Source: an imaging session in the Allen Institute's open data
# One visual cortex neuron hears the same picture through different synapses

A mouse walked for 49 minutes while striped patterns flashed before it. Then, partway through a run of identical patterns, it stopped. The average visual input to one neuron in its primary visual cortex hardly changed, but the synapses delivering that input did. The strongest ones all but ceased to respond, and others that had carried little took up the signal. The cause may have lain in the state of the brain or in the position of the eye.

This is the most striking of several signs that the cell's inputs lead largely separate lives. Neighbours a few micrometres apart share almost no activity, while three distant synapses behave as one. One input grows with repetition, and another switches off for minutes at a time. The event that the experiment was built around, a pattern arriving at the wrong moment, leaves little trace. Everything measured here comes from one neuron in one session.

## The cell and the experiment

A cortical neuron receives thousands of excitatory synapses on its dendrites. At each one, another cell's axon releases glutamate. This neuron carried a fast green glutamate sensor, iGluSnFR4f, which reports what arrives at individual synapses. It also carried a red calcium sensor, RCaMP3, which at the cell body reports firing. Its dendrites are spiny, so it is probably a pyramidal cell. Its layer is not documented.

Two planes 20 µm apart were imaged more than 100 times a second for 73 minutes. The plane through the cell body held 69 sites of glutamate release, and the second plane held 49. I call these 118 sites synapses, although no anatomy confirms each contact and each can also pick up glutamate from its surroundings. A synapse's response is the rise in its fluorescence after a stimulus appears, as a percentage of resting brightness.

The mouse, an adult male, had been imaged before and had no task. It saw drifting gratings lasting 0.37 s, one every 0.7 s. Two mixed series, each containing 14 drift directions, flanked a 27-minute series in which one grating appeared more than 2,000 times, occasionally early, late or not at all. After five minutes of rapidly changing gratings, the repeated grating returned at irregular intervals. A replay of recorded grating motion, movies and small patches for mapping visual space ended the session.

The basic properties were unremarkable. Gratings excited 93 synapses and suppressed 8, and at 90 the level of glutamate during the grating depended on its direction. The average response was 5% and reached half its height 150 ms after the screen changed. Twenty-one synapses had a detectable receptive field, and 20 of those lay in one small region at the edge of the mapped area.

## The inputs changed around the time the mouse came to rest

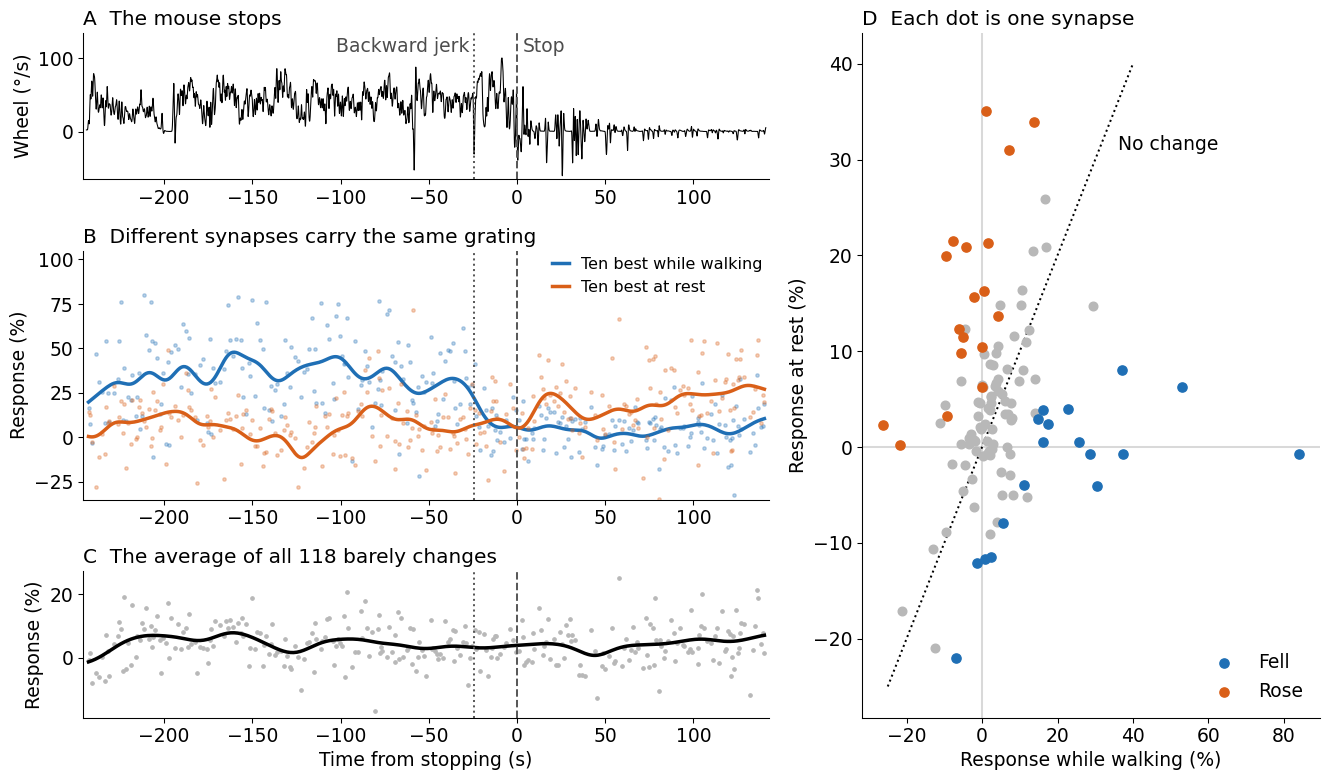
The mouse stopped during the irregular series, so the same grating can be compared over 167 presentations before and 97 after. The average synapse responded by 4.7% during walking and 4.4% at rest. Beneath that steady average, 35 synapses changed significantly: 17 fell and 18 rose, in both planes. The strongest input went from 84% to zero.

The pattern of strong and weak responses across synapses was consistent within each period. It correlated at 0.86 between the two halves of the walking period and at 0.70 between the two halves of the rest period. Between walking and rest it correlated at only 0.11. Slow drift is a poor explanation, since the walking pattern still resembled that of the repeated series, which had ended 11 minutes earlier (0.64).

The exchange was lopsided. Measured on trials not used to choose them, the ten best synapses during walking fell from 35% to 4%, while the ten best at rest rose from 6% to 21%. A few large inputs gave way to more modest ones. The fall began abruptly about 20 seconds before the stop, when the wheel jerked briefly backwards. The mouse then walked on at full speed, so the fall cannot have been a consequence of the legs being still.

The tissue shifted sideways under the microscope at about this time, which raises the worry that synapses simply slid out of view. However, two similar shifts earlier in the session left the pattern intact (0.90 and 0.87). Resting brightness fell by only 11% at the ten fading synapses, against 5% overall. Most tellingly, seven of the ten later responded reproducibly to a movie while the mouse was still resting. They remained visible and able to release glutamate, but had stopped answering this grating.

Other work shows that locomotion favours particular cell types as early as the visual thalamus (Nature Communications, 2018, PMC6242985), and that arousal alters even the output of the retina (Neuron, 2020, PMC7427318). One guess is that a change of internal state preceded the stop and changed which upstream cells responded. Another is that the gaze or eyelid moved, and no eye measurements were available. Each grating began with its stripes in the same place and drifted through less than one cycle, so a shift of gaze alone could change which cells answered it. This was a single transition, so it shows that such an exchange can occur without establishing that stopping brings one.

## Glutamate in one plane shares the cell's orientation preference

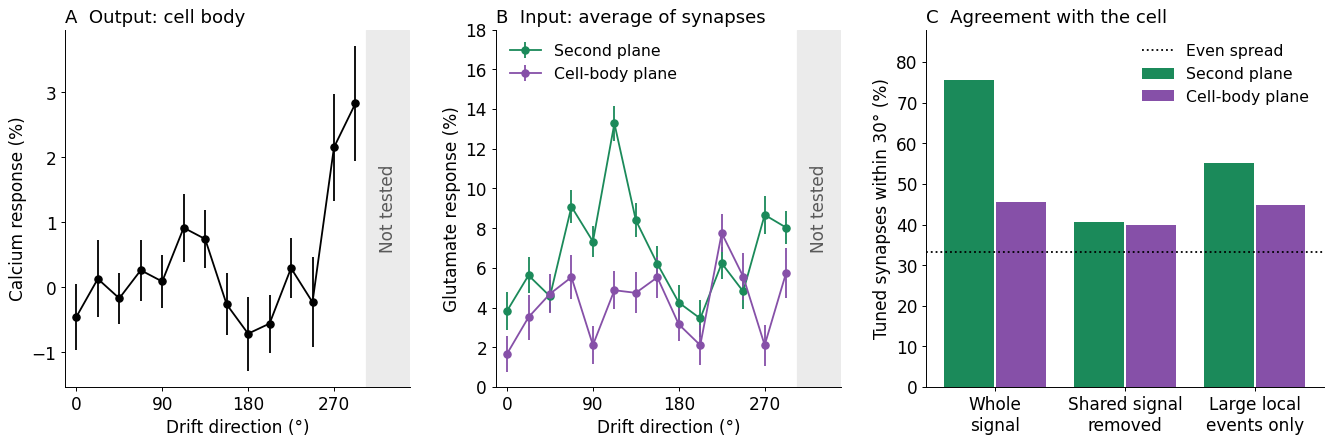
The cell body preferred gratings drifting along an axis of about 110°, with a plausible range of 100° to 125°. Along that axis it leaned towards one direction. Its calcium rose by 2.7% on average for 292.5° and by 0.9% for the opposite direction, 112.5°. That difference is uncertain (p = 0.07) and partly one of timing, since the response to 112.5° came later. The two directions just beyond 292.5° were never shown, so the true peak may lie further round.

Synapses in the second plane agreed closely about the axis. Of 36 tuned synapses there, 28 preferred an orientation within 30° of the cell's, where an even spread would give 12. In the plane of the cell body only 24 of 54 did. The cell's own firing is unlikely to have created the agreement by leaking into the glutamate signal, since the bias remained on trials without a detected burst.

Most of that agreement came from a signal common to the whole second plane. With it removed, about 40% of tuned synapses in each plane matched the cell, close to the third expected by chance (panel C). The common signal could be many weak inputs tuned alike, or glutamate spreading from the surrounding tissue. Large local glutamate events, which are more surely synaptic, kept a weaker bias: 16 of 29 tuned synapses matched in the second plane and 17 of 38 in the other.

The measured input did not share the cell's leaning in direction. Synapses in the second plane responded most to 112.5° (13%) and less to 292.5° (8%), the reverse of the cell body. Even for their worst direction they gave about 3%, while the cell body gave nothing for many directions.

A firing threshold acting on broad, mildly biased excitation could produce the orientation preference. Any preference for direction would need something else, such as unseen synapses, inhibition or the timing of inputs. In other work, layer 2/3 neurons largely kept their orientation tuning after individual dendrites were cut away (Nature Communications, 2019, PMC6879601). A bias spread thinly over many synapses could give that kind of robustness.

## Bursts follow a small rise at many synapses

The cell body produced 175 clear calcium transients. These were probably bursts of spikes, since single spikes could easily go undetected. In roughly the last tenth of a second before a transient, glutamate across the synapses was 3.5 ± 0.5 percentage points higher than at the same moment of matched stimuli (159 transients; ± gives the standard error throughout). That excess is comparable to the whole average response to a grating.

The excess was widely spread. Ninety of the 118 synapses leaned upward, and the five largest contributors supplied only about a quarter of it. Large local events increased too, so it was not just diffuse glutamate. The cell therefore tends to burst when many of its inputs are slightly more active together, probably during brief surges in the surrounding network.

Detected bursts became much rarer over the session, from about ten a minute in the first mixed series to about two in the second. Glutamate responses did not decline (4.7% and 5.5%). The cell may have become less excitable or more inhibited. But the red signal also faded, and dipped for several minutes during the second series, so part or all of this decline could be optical.

## Three distant synapses act as one

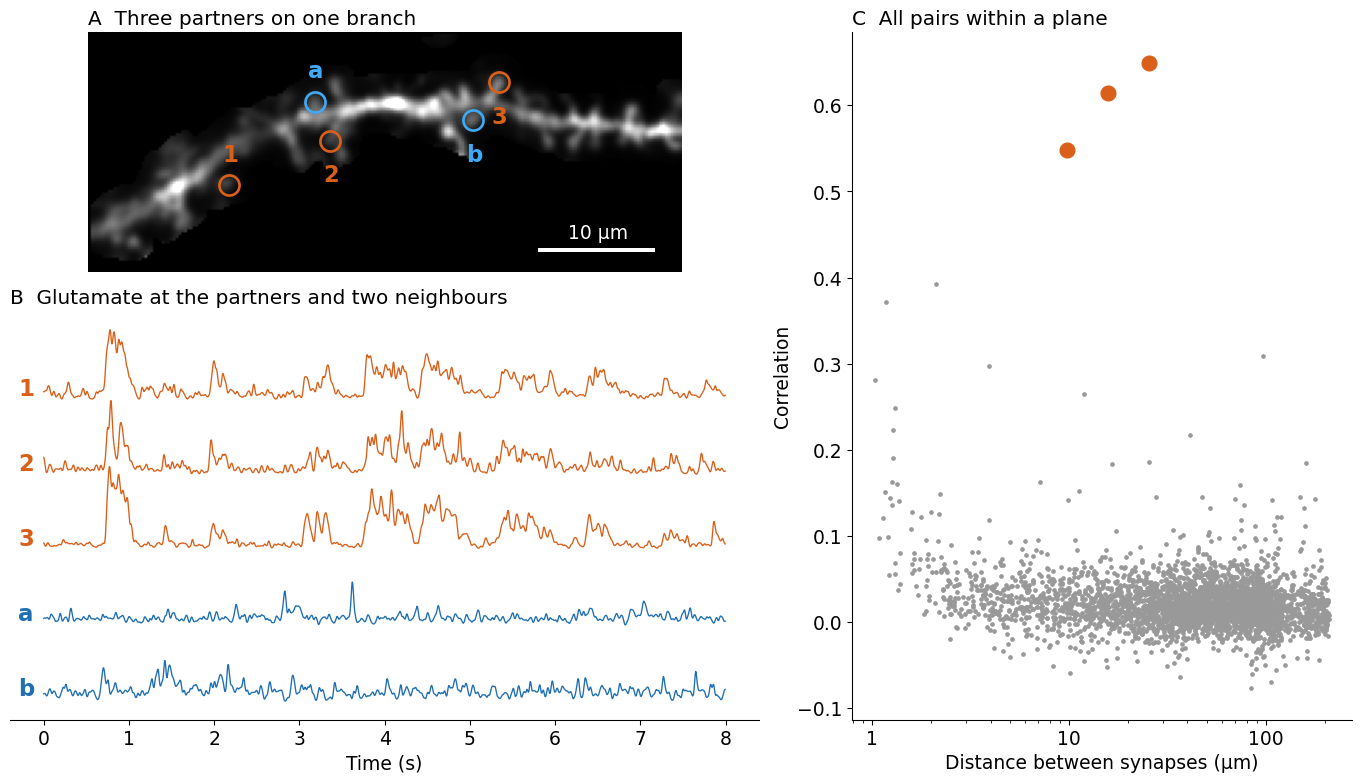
Most pairs of synapses were nearly independent. Their moment-to-moment activity had a median correlation of 0.08 at separations of 1–2 µm, 0.03 at 2–5 µm and 0.02 at greater distances. Similarity of direction tuning was also slight: 0.12 for the closest pairs and 0.02–0.07 for the rest, against 0.58 for a synapse compared with itself on other trials. Because light and glutamate both spread, even the small excess among close neighbours need not mean clustered wiring.

Three synapses on one long branch in the cell-body plane broke the rule. They lay 10, 16 and 26 µm from one another, yet correlated at 0.55 to 0.65, the three highest values in the cell. Their activity coincided with no lag measurable at 5 ms resolution, and their tuning curves matched (0.79 to 0.94). They stayed coupled in both halves of the grating experiments, after allowing for the stimulus and for fluctuations common to the whole plane. The 15 other synapses along that stretch correlated at 0.07 or less with the outermost partner, which argues against movement or a cloud of glutamate.

The simplest explanation is a single axon running past the branch and releasing glutamate at three points. Fittingly, the three lie on an almost straight line, though so does about one in seven comparable trios on this branch. If all three are contacts on this cell, one upstream neuron has three votes on one branch. The axon was not traced, so this remains an inference. A weaker partnership (0.37) linked synapses on different branches in the two planes. On these dendrites, the strongest shared activity seems to depend on which axon supplies a synapse, with position mattering much less.

## Mistimed gratings draw no clear error signal

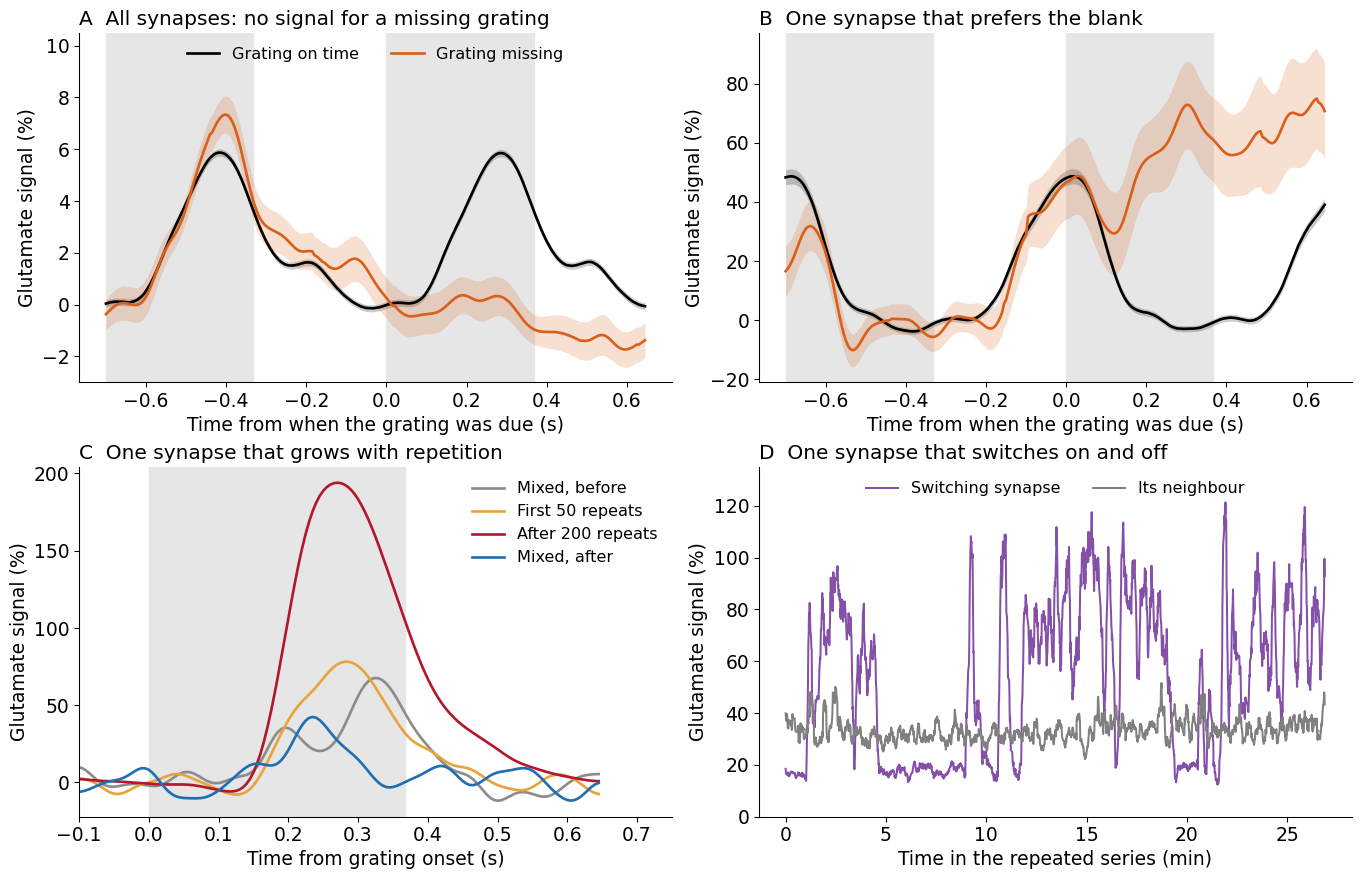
If these inputs reported broken expectations, they should react when a grating fails to appear in a long run of punctual ones. They did not. On 65 occasions when the grating was omitted or long overdue, average glutamate changed by −1.2 ± 0.8%, compared with +3.4% for a real grating (panel A). No single synapse showed a significant rise, and the cell body showed none either. No synapse treated the gap detectably differently in the regular and irregular series.

Gratings that arrived off schedule drew nearly ordinary responses. The usual blank lasted about a third of a second. After blanks of 0.15, 0.5 and 1 s, glutamate during the grating differed from normal by 0.4 ± 0.7, 0.5 ± 1.1 and 1.2 ± 0.5 points. The last is a hint of enhancement (p = 0.09 against randomly chosen ordinary trials). It grows to about 3 points if measured from the level just before the grating, because glutamate sinks during a long blank. With about 35 trials of each kind, modest effects could have been missed. The repeated grating was also one that this cell barely responded to.

Some inputs did fill the gaps. One began rising about 200 ms after each grating ended and was cut off by the next (panel B). When the next failed to come, it stayed high. Compared only with ordinary trials it would pass for an omission detector, but its rise began before anything had gone wrong. It probably comes from a cell that gratings suppress and blanks release. Recordings of cortical neurons likewise find activity that ramps through omissions without interruption (Science Advances, 2025, PMC12094227), and ramps that reflect recovery from the last stimulus (Science Advances, 2026, PMC13496207).

The rhythm did reach the animal. Its walking speed rose and fell by about 10% in step with the gratings, well beyond chance. Allowing for those speed changes and for tissue movement left the synapses' responses essentially unchanged.

## Two inputs responded more during repetition

Repeating a stimulus commonly weakens cortical responses. Here the average synapse responded by 2.9% over the first 500 or so repeats and 3.6% over the last 500. A handful of synapses weakened over that time, and about as many strengthened.

Two responded far more to the grating when it was repeated than when it appeared among other directions. One gave 26% in the first mixed series, 32% during the first 50 repeats and 94% on average after the first 200, despite several brief relapses (panel C). Back in the mixed series it gave 13%. The other roughly doubled, from 17% to 38%, and did so within the first 50 repeats. The two lay almost 100 µm apart but fluctuated together (a correlation of about 0.3), so they may reflect one upstream change. Input during repetition was very uneven, with five synapses supplying a third of the summed increase in signal.

Timing could change too. One synapse released glutamate about 230 ms after this grating ended in the mixed series, but about 140 ms after it in the repeated series. Its later timing returned with the mixed gratings.

These changes reversed, so they do not look like lasting learning. Inhibition onto the upstream cells may tire during repetition, freeing a few of them to respond more. There is also a plainer possibility. The synapse that grew most already gave about 75% to the neighbouring direction, 22.5° away, in the mixed series. A small shift in its tuning could explain most of its growth, and so might eyes displaced by minutes of one-way motion. The other inputs, taken together, did not shift that way: their pattern still matched the repeated direction better than its neighbour (0.69 against 0.42).

## One input switches off for minutes

One synapse alternated between two states while the stimulus stayed the same (panel D). It was active for 66% of the repeated series, in spells of up to five minutes. In between, its signal dropped to a flat floor about a quarter as high, once for 265 seconds. Its grating response was 11% in the active state and under 2% in the quiet one. No other synapse varied so widely.

Its four nearest neighbours, all within 3 µm, differed by 4% or less between those periods, which rules out a local loss of focus. The mouse walked in both states, somewhat more slowly in the active one. This synapse was also among those that stopped responding just before the mouse came to rest. It stayed quiet for the remaining 24 minutes, even when the mouse walked again in the last two.

Either the upstream neuron moves in and out of a responsive state, or its terminal intermittently stops releasing glutamate. The recording cannot separate the two. In either case, the inputs that drive this cell at one moment are only a subset of those wired to it, and the subset can change within a minute while the average gives no sign.

